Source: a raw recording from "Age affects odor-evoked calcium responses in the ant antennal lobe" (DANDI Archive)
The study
The authors image calcium in the antennal lobe of living clonal raider ants (Ooceraea biroi) given general odorants, alarm pheromones or solvent, and ask whether odour coding differs between young, nurse-like ants (about two weeks) and older, forager-like ants (about two months).

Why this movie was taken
It is one of many recordings across ages and stimuli, here a solvent control: an 18-day-old worker given paraffin oil alone, triggered from 2.4 to 7.4 s. GCaMP6s (brighter when calcium rises) is in Orco-positive olfactory sensory neurons, whose axons end in the glomeruli. Right lobe; up is lateral, right anterior, though the picture may be rotated or mirrored. Two-photon, 40 volumes 1.21 s apart, 0 to 47.18 s; 0.385 µm pixels. Top row: mean of 4 planes 25-70 µm deep; bottom: 4 planes 85-130 µm deep; other planes are missed. Left: fluorescence, contrast set separately per row. Right: change (dF/F) from the first 3 volumes, dark grey none, brighter a rise, black a fall. Planes were rigidly aligned in x and y, but depth motion remains and can cause flicker or lobe-wide bright and dark mottling; slow dimming can be bleaching.

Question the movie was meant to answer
Does glomerular fluorescence change around the solvent stimulus, where and when, and can any change be told from brain movement or bleaching?

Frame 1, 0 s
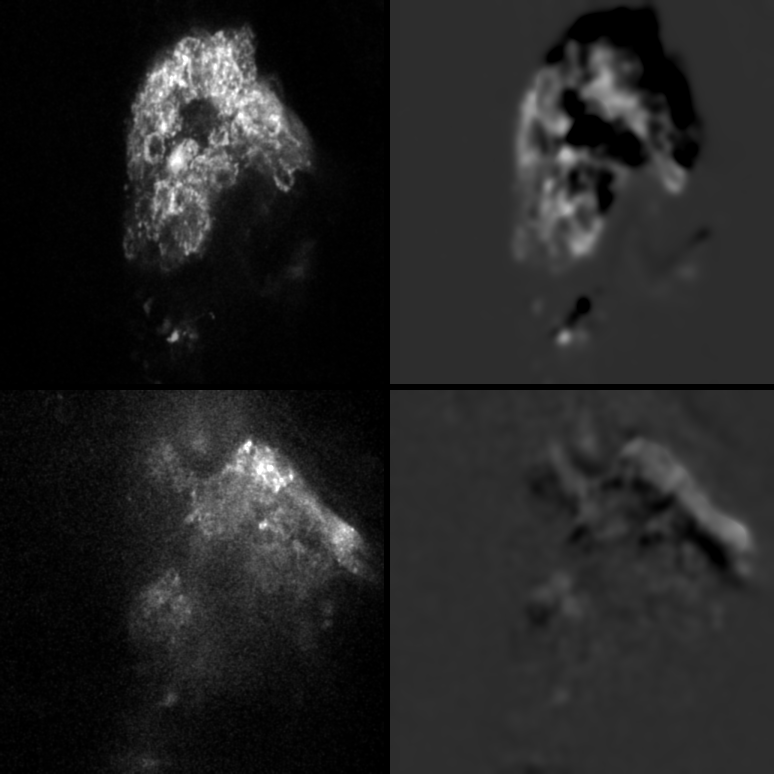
The axon terminals of Orco-positive olfactory sensory neurons fill this antennal lobe. In ants, each neuron typically expresses one main odorant receptor, and neurons sharing a receptor converge on a common glomerulus, where they synapse onto projection neurons and local interneurons. Odorant binding opens receptor-Orco channels in the antenna; spikes then reach the terminals and admit calcium, which GCaMP6s reports. Paraffin oil carries no added odorant, so this trial tests whether solvent, airflow or spontaneous activity alone can drive the glomeruli.

The lobe is now unstimulated, 2.4 s before the trigger. Resting GCaMP6s outlines many superficial glomeruli as rings, consistent with sensory terminals concentrating in their outer shells. The unlabelled gap among them probably holds other neurites or tracts. Deeper, the brightest signal follows one margin, perhaps incoming axon bundles, with fainter neuropil beneath.

The change map is already strongly mottled, though no stimulus has come and this volume belongs to its own baseline. Bright bands lie against dark ones along the lobe's outer edges and the gap, and the deep margin is similarly paired. That suggests the brain shifted during the first three volumes, rather than calcium changing in particular glomeruli. The baseline is therefore compromised, and a real response would need to respect glomerular borders and follow the trigger.

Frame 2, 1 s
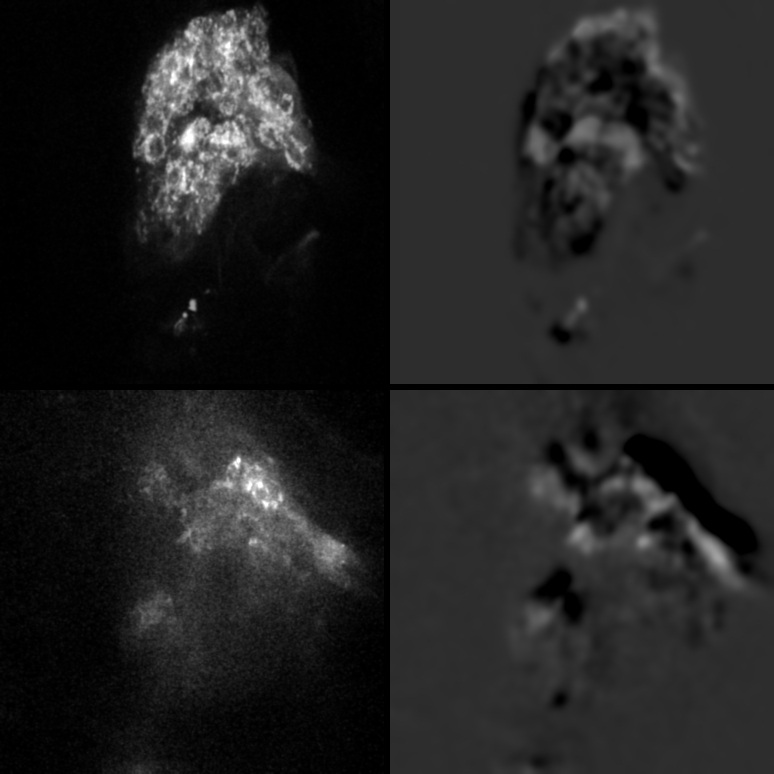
The brain is moving before any solvent arrives, so the antennal lobe is changing place rather than visibly responding. In the superficial planes most of the lobe steps about 9 µm laterally and anteriorly, carrying the compact bright patch and the medial and anterolateral glomeruli together, so this is closer to a slide of the tissue than a swing of one edge. A ring-shaped glomerulus at the posterior border still lies where it was at 0 s, so some of the averaged depths have not moved yet, and glomeruli overlap part of the central gap. The deep planes shift the other way as a block, about 8 µm medially and posteriorly. Since planes at different depths are imaged at different moments within a volume, a brief movement could catch them in different positions; muscle contraction, gut movement or haemolymph pumping are possible sources, though imperfect alignment of single planes could contribute.

The change map nearly reverses its previous pattern: the outer edge and gap rise, while the old position of the deep margin falls. Sensory terminals sharing a receptor would be expected to brighten within their own glomerulus, not in paired bands along tissue borders. A spontaneous calcium rise in the glomeruli overlapping the gap cannot be excluded, but their change in position explains it more simply.

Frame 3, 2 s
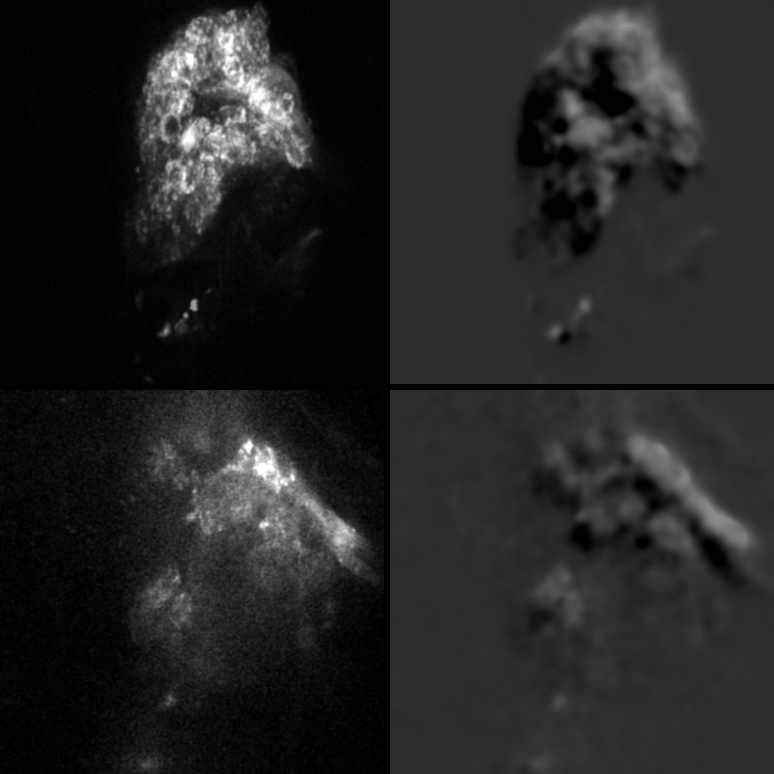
The brain is moving back in the deep planes rather than the glomeruli visibly responding. The deep bright margin, probably incoming sensory axons and glomeruli along the lobe's edge, returns about 8 µm outward as a whole to the place it held at 0 s, so its former position darkens while its outer side turns bright. A deep cluster of glomeruli on the posterior side also comes into sharper view. Superficially, most of the lobe keeps the lateral position it took at 1 s, and the ring-shaped glomerulus at the posterior border, left behind then, now moves anterolaterally to join its neighbours. A wider unlabelled space appears between the lateral and central glomeruli. So the deep planes have returned to their first position while the superficial ones have not, as expected if depths are caught at different moments of a movement or the soft tissue shears.

This volume begins about when the trigger fires, so solvent has probably had little time to reach the antenna and drive sensory neurons. It is also the last baseline volume: because the three are averaged together, a fall in one must be offset by a rise in another, which partly explains the reversal.

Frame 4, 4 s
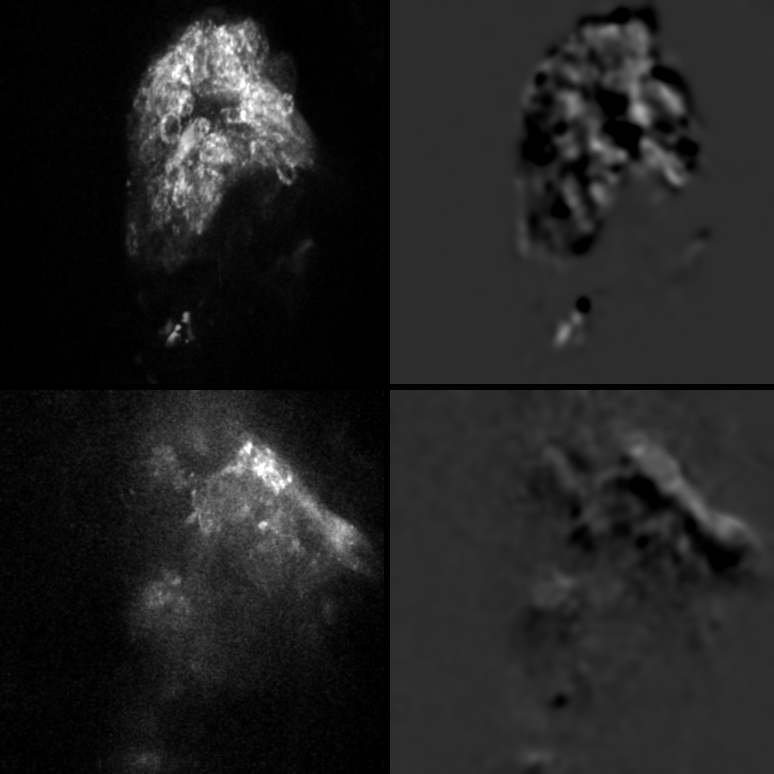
The antennal lobe is still moving about 1.2 s into the solvent window, and no glomerulus shows a convincing calcium response. Superficially, the lateral edge draws back inward, so the broad rise along it at 2 s becomes a dark rim, while a thin bright line appears along the posteromedial edge. A whole-lobe shift or tilt explains these opposite edges better than sensory terminals firing on one side. Many glomerular outlines look streaked, probably because the tissue moved between the planes averaged here.

The central gap still reads as a fall, at least partly because glomeruli filled it in one baseline volume; that need not mean its terminals lost calcium. Deeper, the bright margin holds nearly the same place, with its rise outside and fall inside persisting against a motion-blurred baseline. GCaMP6s should be fast enough to begin reporting strong input by now, if the vapour has reached the antenna, but a weak response could be hidden by this movement.

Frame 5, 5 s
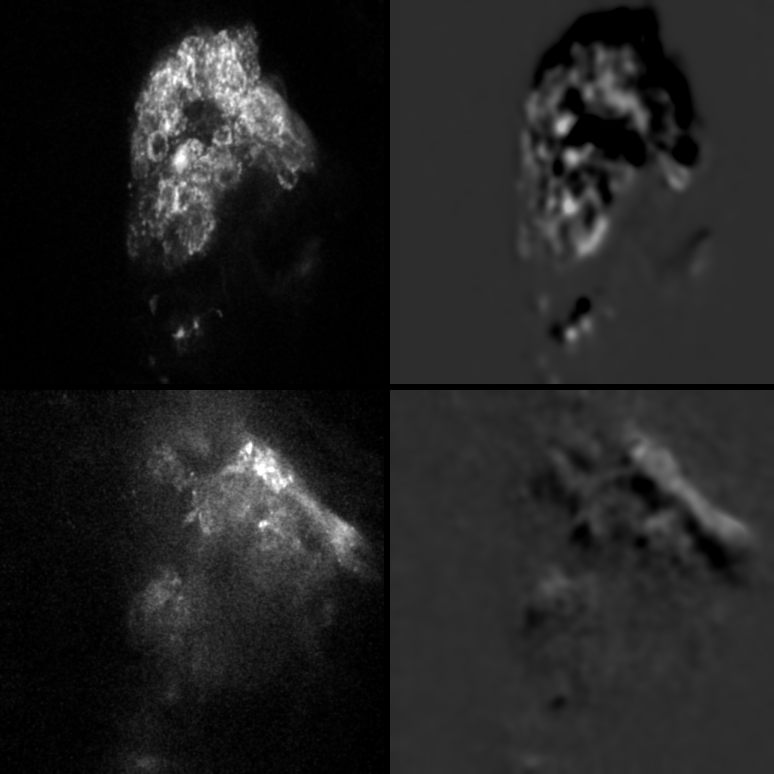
The superficial antennal lobe has shifted medially and posteriorly as one block, now about 9 µm from where it lay at 2 s, and this explains most of the change about 2.4 s into the solvent window. Its lateral edge has drawn back further, leaving a broad dark rim, while a crescent-shaped rise lines its medial end as glomeruli are carried into that space. Glomerular rings are crisper than at 4 s, because the averaged depths have come back into register. The central fall is wider because unlabelled space now occupies places where sensory terminals lay during most of the baseline.

The shift also offers a useful test: the tissue lies within about 2 µm of its 0 s position and shows nearly the same slice. Compared glomerulus by glomerulus with 0 s, before any solvent, no superficial region is more than about 2% brighter and most are slightly dimmer. The compact, filled patch just medial to the gap, which could resemble a glomerulus receiving active input, was already there at 0 s and equally bright. The superficial sensory terminals therefore give no sign of an early solvent response at these depths. The deep margin and posterior cluster barely change, arguing against a lobe-wide response there, though not against a weak or local one.

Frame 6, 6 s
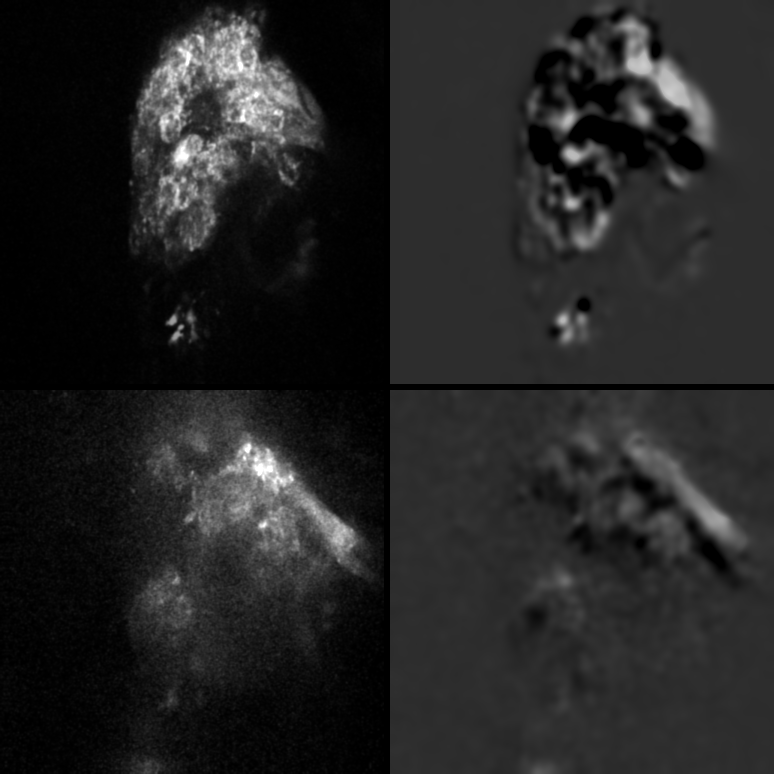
The antennal lobe's superficial depths fall out of register about 3.6 s into the solvent window, so brain movement remains the main signal. Most glomeruli stay in the medial position they held at 5 s, creeping back only about 2 µm, and the crescent-shaped rise at the medial end hardly moves. Meanwhile tissue at some of the averaged depths has already stepped about 8 µm outward, laying an extra band of labelled terminals beyond the old edge. The anterolateral rim therefore flips from a strong fall to a broad rise without the lateral glomeruli themselves swinging outward, and the picture looks like two positions superimposed. A calcium rise confined to the rim would not bring new tissue outside the previous outline.

The compact patch medial to the gap persists without brightening and shifts slightly with its neighbours. That favours a stable cluster of sensory terminals or axons over a calcium response building with the solvent, though a small sustained response elsewhere remains possible. Beyond the lobe's medial end, labelled puncta become more numerous, with rises beside falls, as expected if fine processes cross the imaging planes. The deep margin and posterior cluster look slightly sharper but largely unchanged, giving no sign of a widespread sensory response.

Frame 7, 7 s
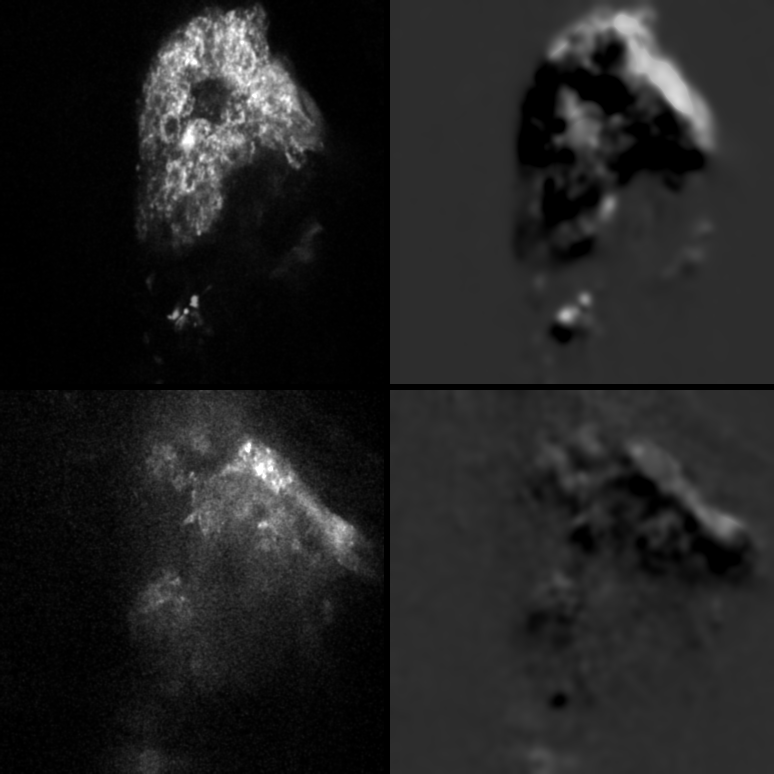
The rest of the superficial antennal lobe now steps about 7 µm laterally and anteriorly, about 4.8 s into the solvent window, rejoining the depths that had already moved. Lateral, anterolateral and medial glomeruli, the compact patch near the gap and the puncta beyond them all shift together, so brain motion still explains most of the change. The crescent-shaped rise at the medial end is largely replaced by a fall as labelled terminals leave that space, and the anterolateral rim stays bright because tissue fills space that was often empty during the baseline. The patch travels with its neighbours without clearly brightening, which further weakens the idea of a building glomerular response.

Falls spread across the posterior and medial superficial lobe. In the deep planes, falls also spread inside the margin, whose anterior end dims, and a small labelled spot medial to the posterior cluster disappears while a diffuse signal further medially strengthens slightly. That exchange points to a slightly different depth. Superficial glomeruli remain bright and crisp, so a general loss of calcium is unlikely; bleaching would probably not come this abruptly. A different slice through the tissue, compared with a baseline blurred by movement, is more plausible, though weak inhibition of sensory terminals cannot be excluded.

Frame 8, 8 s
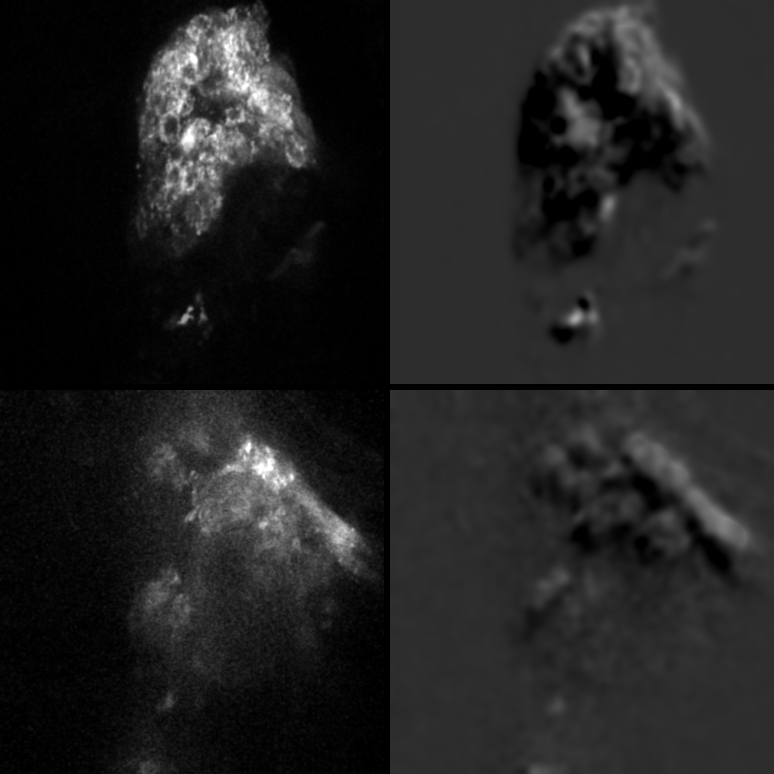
Some depths of the superficial antennal lobe slip back medially and posteriorly about 1.1 s after the solvent trigger ends, while most glomeruli stay where they were at 7 s. No glomerulus shows a clear offset response. The strong rise along the anterolateral edge fades because terminals at those depths have left the outer space, rather than because calcium visibly decayed within fixed glomeruli. The same displaced terminals now overlap part of the central gap. The arrangement closely resembles that at 2 s, just as the trigger fired. Compared with that volume, most superficial glomeruli are slightly dimmer and none is more than about 10% brighter, within the range that small changes of position produce here.

Some rings also appear in the change map, but they probably reflect sharp glomerular shells compared with a blurred baseline. The compact patch near the gap stays in place without clearly brightening, and the medial puncta rearrange rather than rise together.

In the deep planes, falls inside the margin shrink, the posterior cluster looks slightly stronger and the small spot medial to it reappears. Release from weak inhibition could brighten the margin and cluster after the stimulus, but the spot's return favours movement, and much of the superficial fall persists.

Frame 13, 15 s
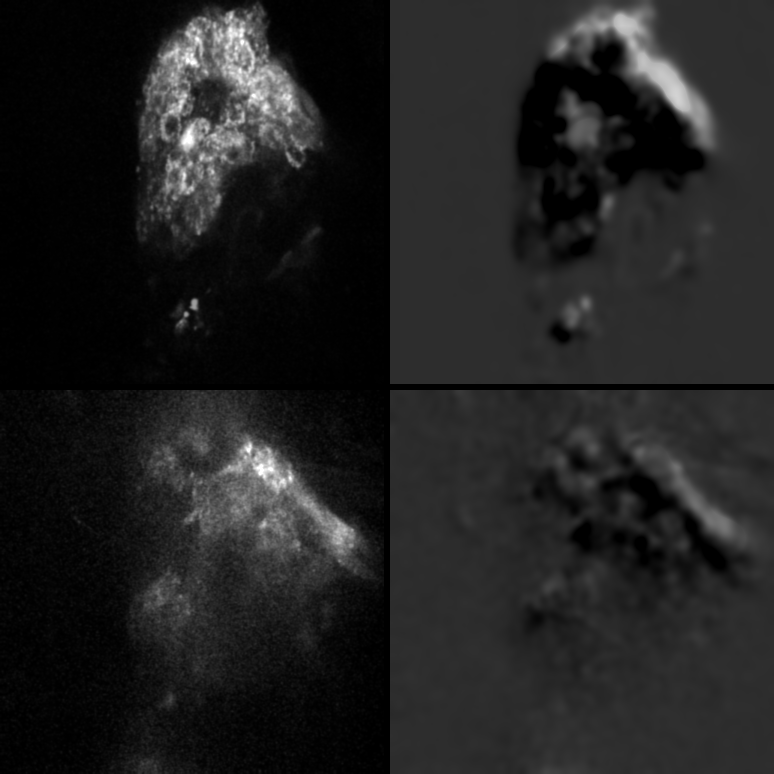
The superficial depths that had slipped medially step outward again between about 10 and 11 s, roughly 3.5 s after the trigger ends, and the lobe then holds that position to 15 s. The step is again about 8 µm laterally and anteriorly and again involves only some of the averaged depths; the glomeruli elsewhere hardly move. The edge now lies beyond its 8 s outline and the central gap reopens, so a strong rise returns along the rim while falls deepen behind it. This restores the 7 s arrangement, so the tissue is switching between recurring positions, perhaps through muscle or gut contractions. A late offset response in sensory terminals could also start abruptly, but would not by itself move the lobe's outline.

The compact patch near the gap keeps its place without a sustained brightening, through both positions, further supporting stable resting fluorescence. The deep planes dim briefly at 10 s, when the small spot medial to the posterior cluster vanishes again, and recover at 11 s; the cluster then dims a little towards 15 s while the margin keeps its paired rise and fall. Superficial glomeruli remain bright, so bleaching does not explain the sudden falls. No solvent-linked glomerular response is evident.

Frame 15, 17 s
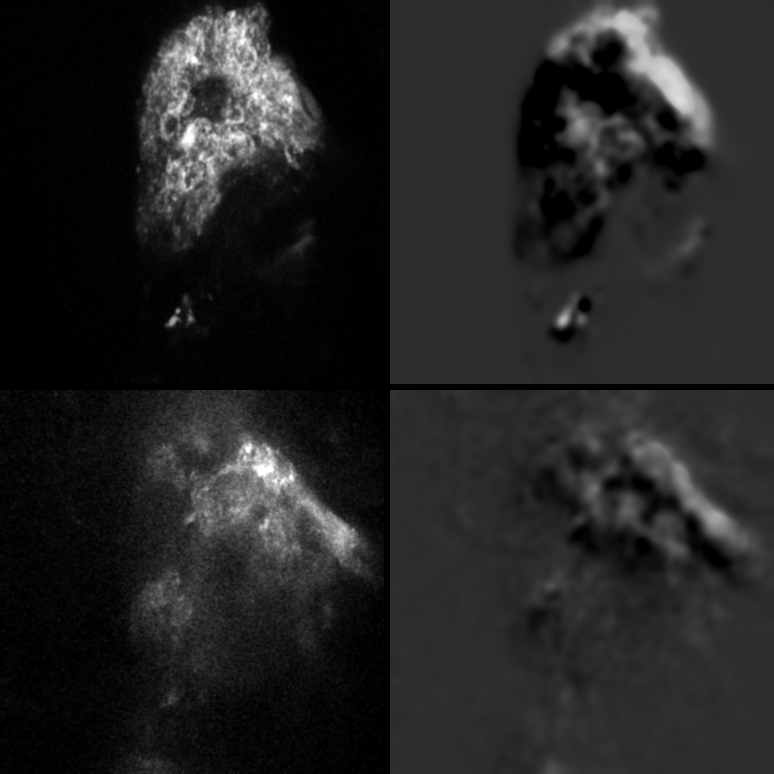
The antennal lobe keeps its outward position, but the tissue being sampled appears to creep in depth about 9.5 s after the trigger ends. The lateral outline and central gap barely move. Meanwhile, a group of superficial glomeruli between the gap and the anteromedial edge changes from mostly a fall at 15 s to ring-like rises by 17 s, and their shells look crisper.

Spontaneous or delayed firing of the sensory neurons supplying these glomeruli could also raise calcium here. But labelled structures outside the glomeruli change too: the medial puncta rearrange, leaving a rise beside a fall, and the faint process anteromedial to the lobe shifts and strengthens. The falls inside the deep margin also shrink, while the margin stays in place. Slow tilt or relaxation in depth explains these changes together more simply, although a small local calcium rise cannot be excluded. The compact patch near the gap remains stable.

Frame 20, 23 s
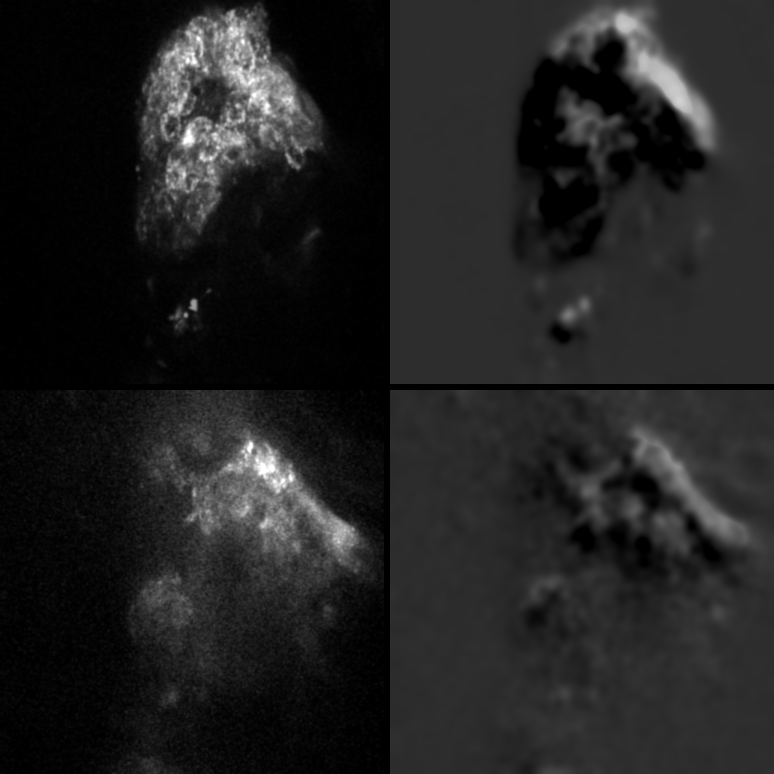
The antennal lobe is flicking between a few recurring positions, 9.5 to about 16 s after the trigger ends, rather than developing a late response. The ring-like rises among the anteromedial glomeruli give way to a broad fall at 19 s, largely return by 21-22 s, and weaken again at 23 s. The anterior edge of the lobe's medial arm briefly rises at 19 s, and the medial puncta rearrange with each excursion. The 23 s arrangement is not identical to 19 s: the faint anteromedial process dims and the puncta's former fall becomes a rise, so the tissue probably tilts or shifts in depth along more than one path.

This reversibility corrects my 17 s suggestion of slow relaxation. Repeated bursts in sensory neurons could make glomeruli flicker, but would not move structures outside them. The compact patch stays stable, and the recovery at 21-22 s argues against bleaching as the cause of the falls.

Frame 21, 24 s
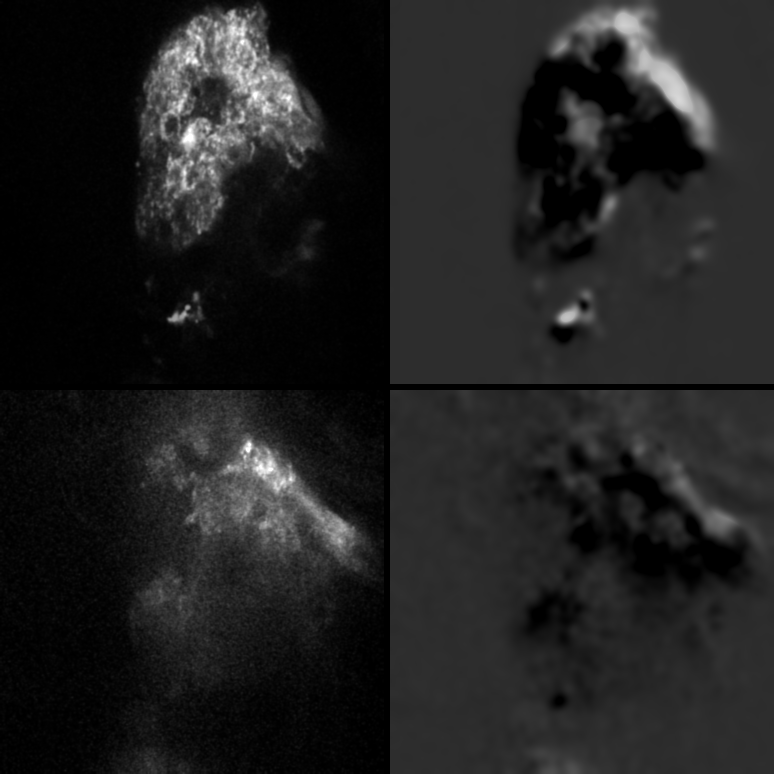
The antennal lobe makes another excursion about 17 s after the trigger ends, and this one reaches the deep planes most strongly. The deep margin loses much of its rise, especially laterally, while falls spread through the glomeruli behind it and into the posterior cluster. Because the margin stays nearly in place, a drop in terminal calcium could look similar; in fruit flies, GABA from local interneurons can suppress sensory terminals.

However, a small labelled spot medial to the posterior cluster vanishes as a diffuse signal strengthens at the medial end of the field. Superficially, the medial arm's anterior edge extends into unlabelled space, the faint anteromedial process changes into a broader curved structure, and the puncta rearrange into a brighter group. Structures replacing one another at both depths favour a tilt or depth shift over inhibition, and the change is too abrupt for bleaching. The compact patch stays bright, and no solvent-linked response emerges.

